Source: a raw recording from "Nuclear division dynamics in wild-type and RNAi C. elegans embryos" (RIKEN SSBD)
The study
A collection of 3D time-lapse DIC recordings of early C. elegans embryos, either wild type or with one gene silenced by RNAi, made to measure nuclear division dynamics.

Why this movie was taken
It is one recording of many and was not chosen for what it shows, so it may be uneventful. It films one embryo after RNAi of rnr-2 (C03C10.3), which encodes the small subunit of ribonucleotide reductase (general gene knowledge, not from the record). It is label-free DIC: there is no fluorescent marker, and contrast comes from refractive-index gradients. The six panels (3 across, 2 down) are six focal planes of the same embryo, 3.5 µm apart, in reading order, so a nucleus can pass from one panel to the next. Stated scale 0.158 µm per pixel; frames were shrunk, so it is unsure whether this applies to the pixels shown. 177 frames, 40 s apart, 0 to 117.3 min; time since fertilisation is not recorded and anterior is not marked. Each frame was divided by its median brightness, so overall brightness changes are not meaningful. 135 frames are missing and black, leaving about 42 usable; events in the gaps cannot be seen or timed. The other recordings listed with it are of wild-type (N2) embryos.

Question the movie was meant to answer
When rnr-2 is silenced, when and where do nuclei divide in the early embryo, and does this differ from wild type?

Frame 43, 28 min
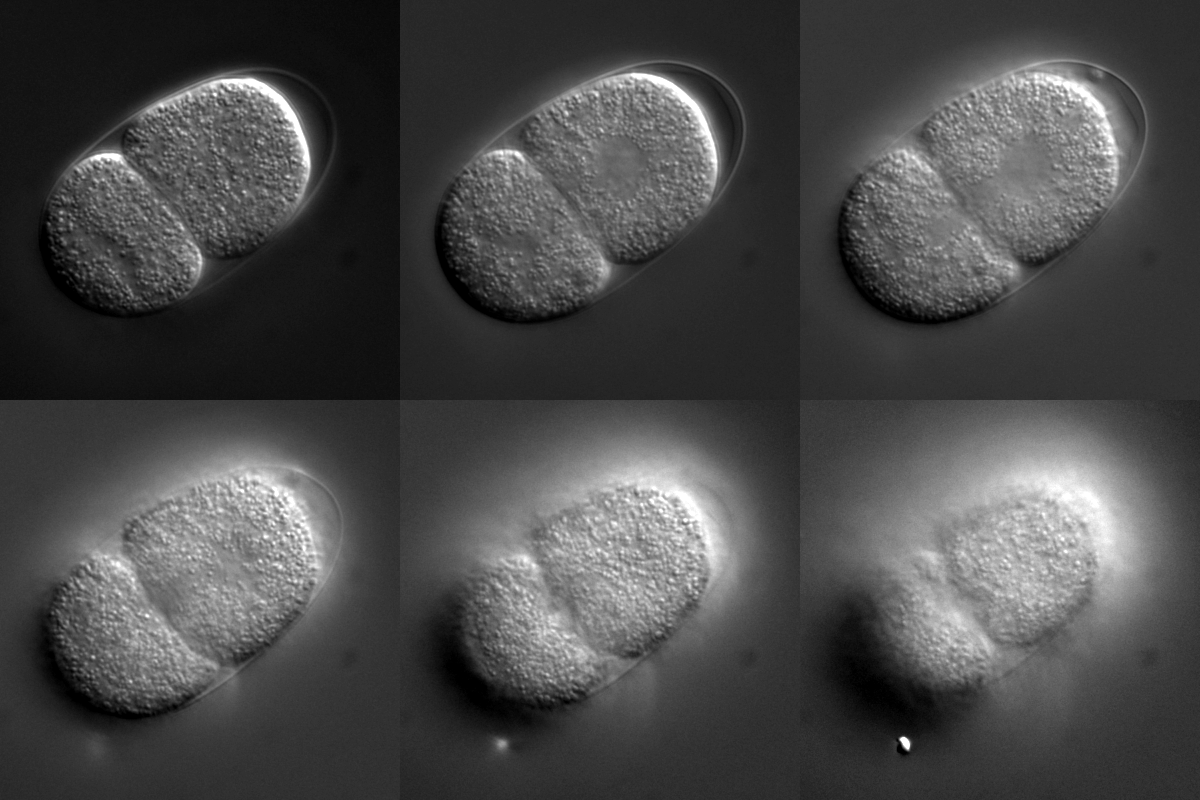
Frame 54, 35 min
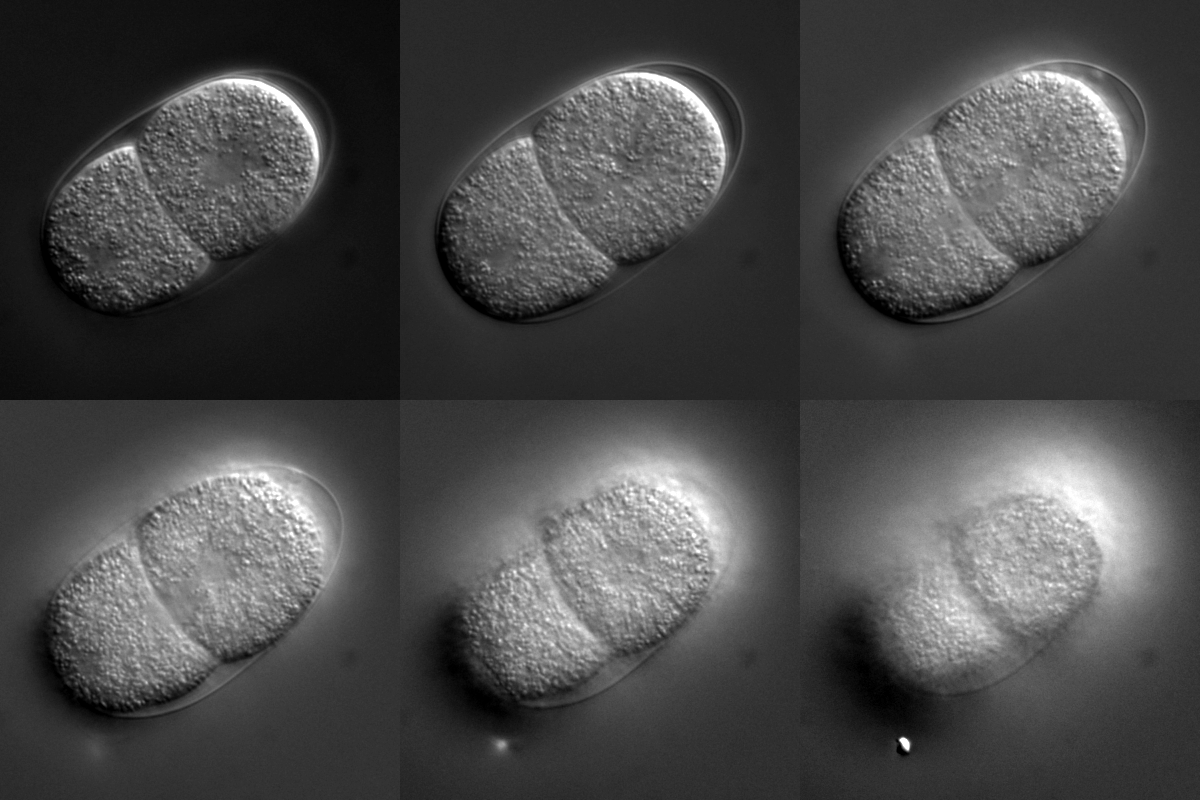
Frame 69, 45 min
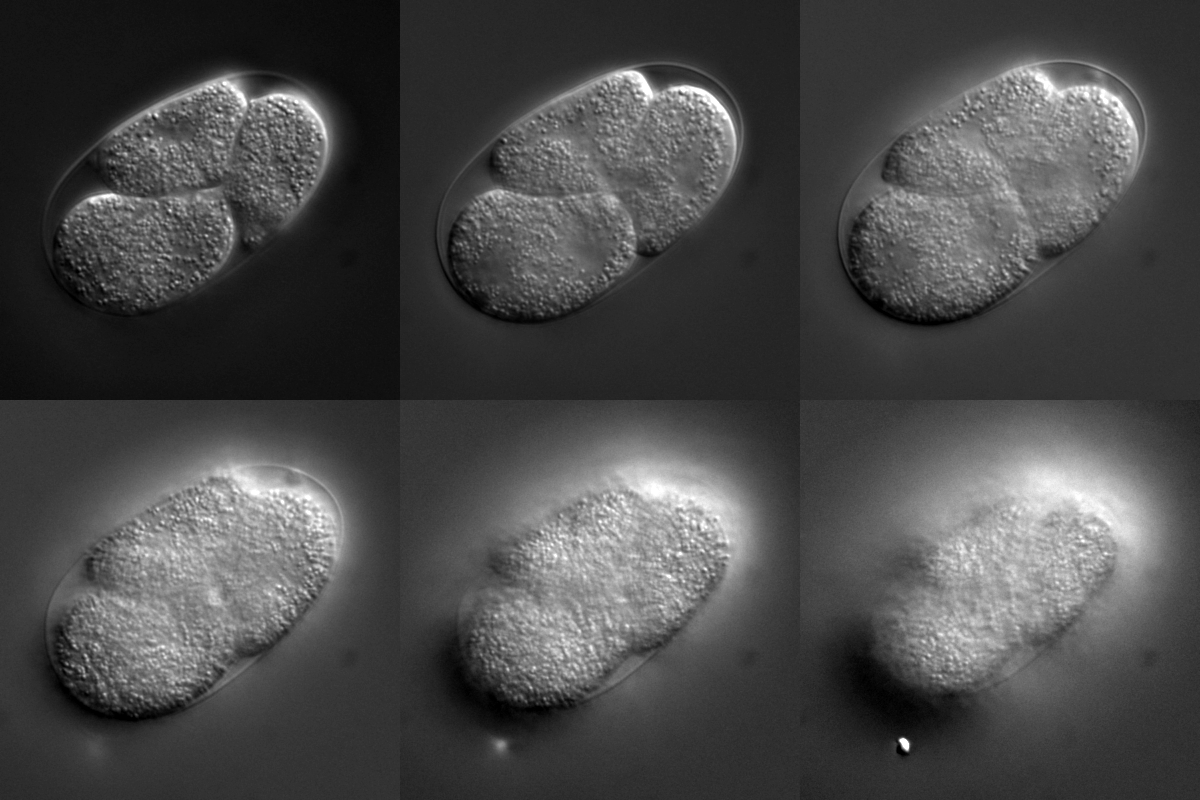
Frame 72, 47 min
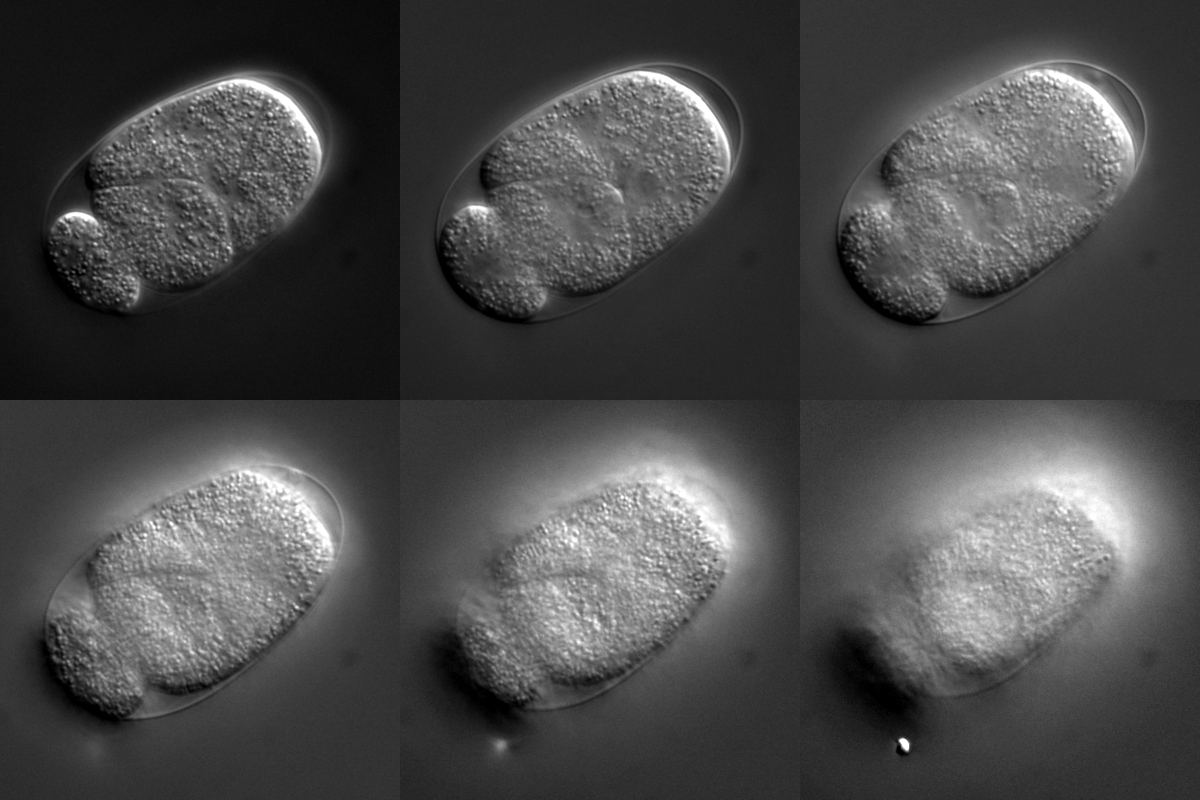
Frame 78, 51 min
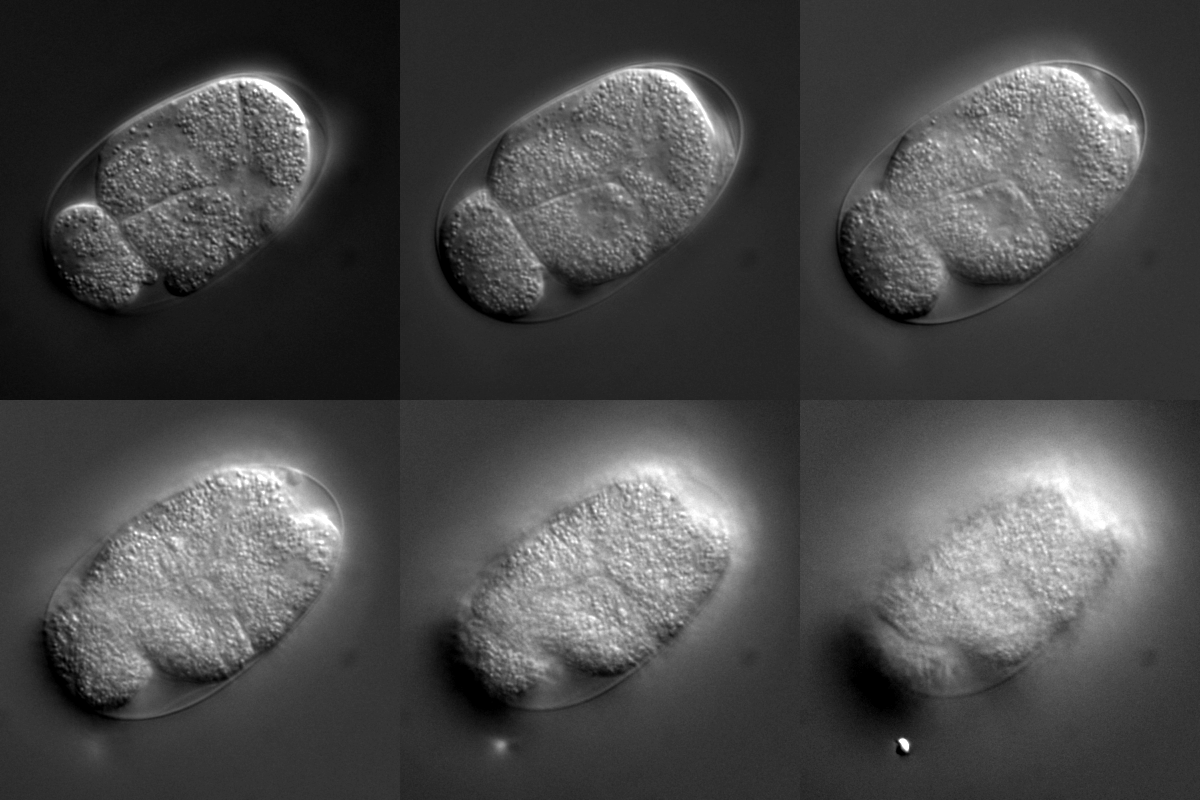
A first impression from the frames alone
Blastomeres keep rounding, furrowing and relaxing with almost no visible nuclei. Seen: from 28 min cells show diffuse yolk-poor zones without crisp rims, yet AB and P1 cleave, the embryo pinches at 67-69 min, relaxes at 73 min and a cell rounds at 81 min. Established: wild-type daughters regain round 7-9 µm nuclei within minutes, and nuclear depletion of yolk makes them obvious in DIC. Inference: a centrosome and cytoplasmic Cdk oscillator may drive cortical cycles without organised nuclei. Persistent envelope-assembly failure across many cycles is more than a single cut first division predicts.

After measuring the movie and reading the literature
Worm embryo cells cleave with poorly formed nuclei
In one worm embryo treated to deplete a DNA-building-block enzyme, the first division was late and one of the two daughter cells (P1) never showed a normal-sized nucleus in the seven frames we have, yet both daughters divided again; the cause was not tested.

What fails comes first. The finding speaks of all blastomeres and repeated rounding and relaxing. Periodicity cannot be tested with 42 irregular frames, there are no markers for envelope or CDK activity, and in AB the clear zone passes as nucleus-like in 4 of 7 frames, so 'almost no visible nuclei' does not hold as a measured statement for AB.

What remains is narrower. In one embryo after rnr-2 RNAi, both pronuclei form and are crisp. First envelope breakdown comes about 15-17 min after mid-migration, against about 5 min in print for untreated embryos. After the first division P1 has only a small clear zone: 0 of 7 frames reach nuclear size and roundness, against 26 of 34 in four wild types, and radial profiles agree (2.1 um against 3.8-4.2). The zone is small rather than ragged, and enlarges towards 3 um before division. AB zones look ragged early, but are wild-type in size and later as round. Both daughters cleave, AB by 45 min and P1 by 47 min, later than the two wild types timed. The 67-69 min pinch is rounding between cells, followed by more outlines.

Later stages are suggestive only. Smooth round objects stay at 0-4 per frame while wild types reach 10-14, but wild types also have more cells, and at the two-cell stage the counts do not differ. A 4 um spot near the end may be a small nucleus.

Could the excerpt make this? Median division does not change texture ratios, and shrinking was the same for wild types, which show nuclei. No projection or averaging was used. The missing frames hide first anaphase, and P1's zone touches the top plane, so a nucleus partly outside the stack is possible.

The likely cause is replication failure: rnr-1 RNAi is known to delay breakdown and belongs to a cut-phenotype set. This is inference from a related gene. Cycling without nuclei is also known from enucleated embryos, where, unlike here, cytokinesis was impaired; but P1 here may well have chromatin. Envelope-assembly failure and a centrosome or CDK oscillator remain untested. Verdict: a real but narrower phenotype, in keeping with published biology, of low interest.

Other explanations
Not mutually exclusive.
1) Small, fragmented or misshapen nuclei present rather than absent: about 50%. For: AB zones (4 of 7 frames), P1 zone growing, spot at frames 172-177. Against: no rim seen by eye.
2) Normal nuclei missed by DIC, focus or stack range: about 15%. For: P1's zone lies in the top plane at frames 58 and 61, so part could be above the stack. Against: pronuclei are crisp in this movie and nuclei in 4 of 4 wild types with the same processing.
3) Primary envelope-assembly failure (first reader): about 8%, untested. Against: both pronuclei formed in this embryo.
4) Prolonged mitosis or arrest instead of interphase: about 5%. Against: AB and P1 both cleave later.
5) General sickness or light damage: about 10%, a single embryo cannot exclude it.

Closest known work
Nearest: PMC4521082 (opened): rnr-1 RNAi delays nuclear envelope breakdown and is among depletions chosen for a first-cycle cut phenotype. Same enzyme and delay; differs in subunit, markers and first-cycle focus. Left as new: only the DIC record of a small P1 clear zone and continued cleavage after rnr-2 RNAi, in one embryo.
PMC5058509 (opened): hydroxyurea lengthens mid-migration to breakdown from about 300 s to nearly 1400 s. Same kind of delay; a drug, and later nuclei not described in the passages read.
PMC10627822 (opened): enucleated embryos duplicate centrosomes for many rounds, with cytokinesis impaired for several cycles. Same: cycling without nuclei. Differs: here daughters cleave and may have chromatin.
PMC5820297 (opened): hydroxyurea and mcm-7 RNAi give chromatin bridges at the cleavage plane; later nuclei not described in the passages read.

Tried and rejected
Smooth-disc counts: marked the gap under the eggshell; best-disc scores of rnr-2 and wild type overlapped. Radial profiles: separate P1 but not AB. A check shape test: WT 305 AB segmentation failed (31 um object), touching pronuclei merged; replaced by a check, which removed the AB claim of my first draft. Late disc counts: kept as weak, confounded by cell number. An ABa/ABp boundary seen at frame 101 is lost by 111-134; furrow regression cannot be told from movement. Searches on rnr-2 returned nothing relevant.

